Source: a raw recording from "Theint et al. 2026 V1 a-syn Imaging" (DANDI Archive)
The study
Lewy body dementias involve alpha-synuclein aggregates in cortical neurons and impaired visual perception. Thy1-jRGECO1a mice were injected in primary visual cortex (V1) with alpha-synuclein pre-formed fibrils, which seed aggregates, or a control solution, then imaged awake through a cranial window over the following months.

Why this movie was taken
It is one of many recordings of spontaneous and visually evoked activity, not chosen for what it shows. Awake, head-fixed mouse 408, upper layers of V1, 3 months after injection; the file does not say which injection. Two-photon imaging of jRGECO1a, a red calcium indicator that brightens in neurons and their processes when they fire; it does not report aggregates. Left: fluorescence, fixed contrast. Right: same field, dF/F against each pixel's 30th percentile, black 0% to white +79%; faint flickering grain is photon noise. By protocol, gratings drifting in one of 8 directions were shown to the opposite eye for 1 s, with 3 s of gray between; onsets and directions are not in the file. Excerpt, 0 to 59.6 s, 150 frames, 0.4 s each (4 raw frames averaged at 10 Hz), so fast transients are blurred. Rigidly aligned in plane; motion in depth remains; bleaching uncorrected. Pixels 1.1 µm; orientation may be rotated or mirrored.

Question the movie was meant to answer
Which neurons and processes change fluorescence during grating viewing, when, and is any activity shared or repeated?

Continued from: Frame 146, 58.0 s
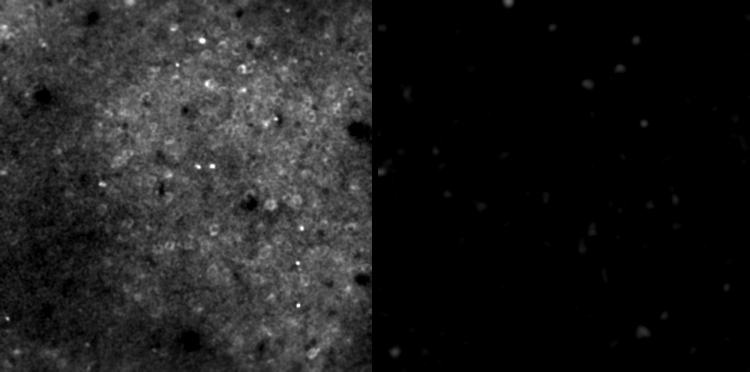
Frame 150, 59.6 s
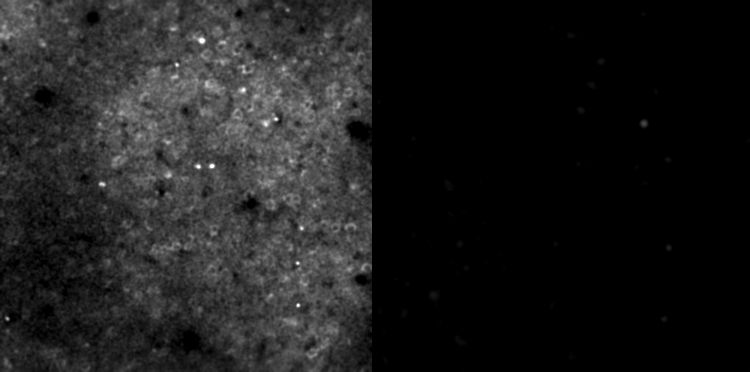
Pyramidal neurons stay almost silent to the end of the excerpt, the longest deep lull seen here. From 58.0 to 59.6 s neuropil remains about 8 to 12% below its usual level while quiet cells and compact spots keep their contrast, so this is low activity rather than lost focus. Bleaching is too slow to explain so abrupt a drop.

One soma raised at 58.0 s returns near baseline by 58.4 s with its ring in view, so calcium probably cleared after real firing; a nearby ringed cell stays raised until 58.4 s, then fades. At 58.8 and 59.2 s neuropil recovers only slightly, and a few scattered somata show weak rises, well below earlier bursts. Gratings or arousal could drive these, but they are too small to tell.

At 59.6 s the strongest remaining signal comes from the small cell that burst at 57.6 s. It had decayed through 58.0 s to nothing at 58.4 s, so this is probably a weak new transient. The neuron beside the central vessel stays quiet. Activity clearly repeats in single cells, and repeats near multiples of 4 s make grating drive likely for some of them.

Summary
Thy1-driven jRGECO1a reports calcium entering spiking pyramidal neurons and their processes in upper V1, then falling as calcium is cleared. Single cells rose and fell within about 0.4 to 0.8 s, and the active set changed within a second or so. Scattered cells and neuropil rose together at times (2.4, 8.0, 17.2, 28.8, 47.6, 51.2 and 57.2 s), with neuropil 7 to 15% above its usual level, and sank together at others (6.4, 10.8, 18.4, 34.0, 50.4 and 58.0 to 59.6 s), 8 to 12% below. Compact spots and outlines of quiet cells did not follow these swings, so depth movement or illumination explains little of them; a small shift near 16 s cannot be excluded. The neuron beside the central vessel fired repeatedly, with its strongest burst at 52.8 s, when a probable dendrite also brightened. Bleaching was minor.

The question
Largely answered. Of 158 sites with clear transients, mostly somata, 60 kept a consistent phase within a 4 s cycle (about 2 expected by chance), and neuropil did so too. The same analysis found 37 of 149 sites in another grating recording of this mouse but none of 112 while it faced a black screen a month later. That cycle matches the stimulus protocol, so grating presentation very probably drives part of the activity. In other mice, V1 neuropil also responds to moving gratings (PMC5519560). Repetition is clear for the vessel-side neuron, the 17.6 s neuron (again at 21.6 and 25.2 s) and an edge neuron (9.6, 29.2, 41.2 and 49.2 s). Directions and exact onsets remain unknown, and the larger broad rises and lulls do not keep one phase, so arousal or other internal drive probably adds to them. One animal with unknown injection cannot show an effect of fibrils.

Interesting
1. Locked cells form two main groups: 21 rise sharply together and peak 1.2 to 1.6 s into each 4 s of the excerpt, while 37 peak more broadly about 2 s later, mostly as the first group is low. These may be responses to grating onset and to its end or the gray. Moderate confidence in the groups, low in the labels. Test by aligning to recorded onsets.

2. A typical locked cell responded clearly in only about a third of cycles. Direction tuning could explain this, with each grating recruiting different cells, but variable arousal could too. Low to moderate confidence. Test with known directions, repeats and running and pupil records.

3. Some compact spots, including a close pair, stay steady while neuropil swings. In V1 neurons, jRGECO1a punctae colocalise with the lysosomal marker LAMP-1 (PMC4846379), so lysosomal indicator is likely for some; lipofuscin is another candidate. They are probably not spiking somata. Test with emission spectra, then lysosomal and phospho-synuclein staining in matched tissue.

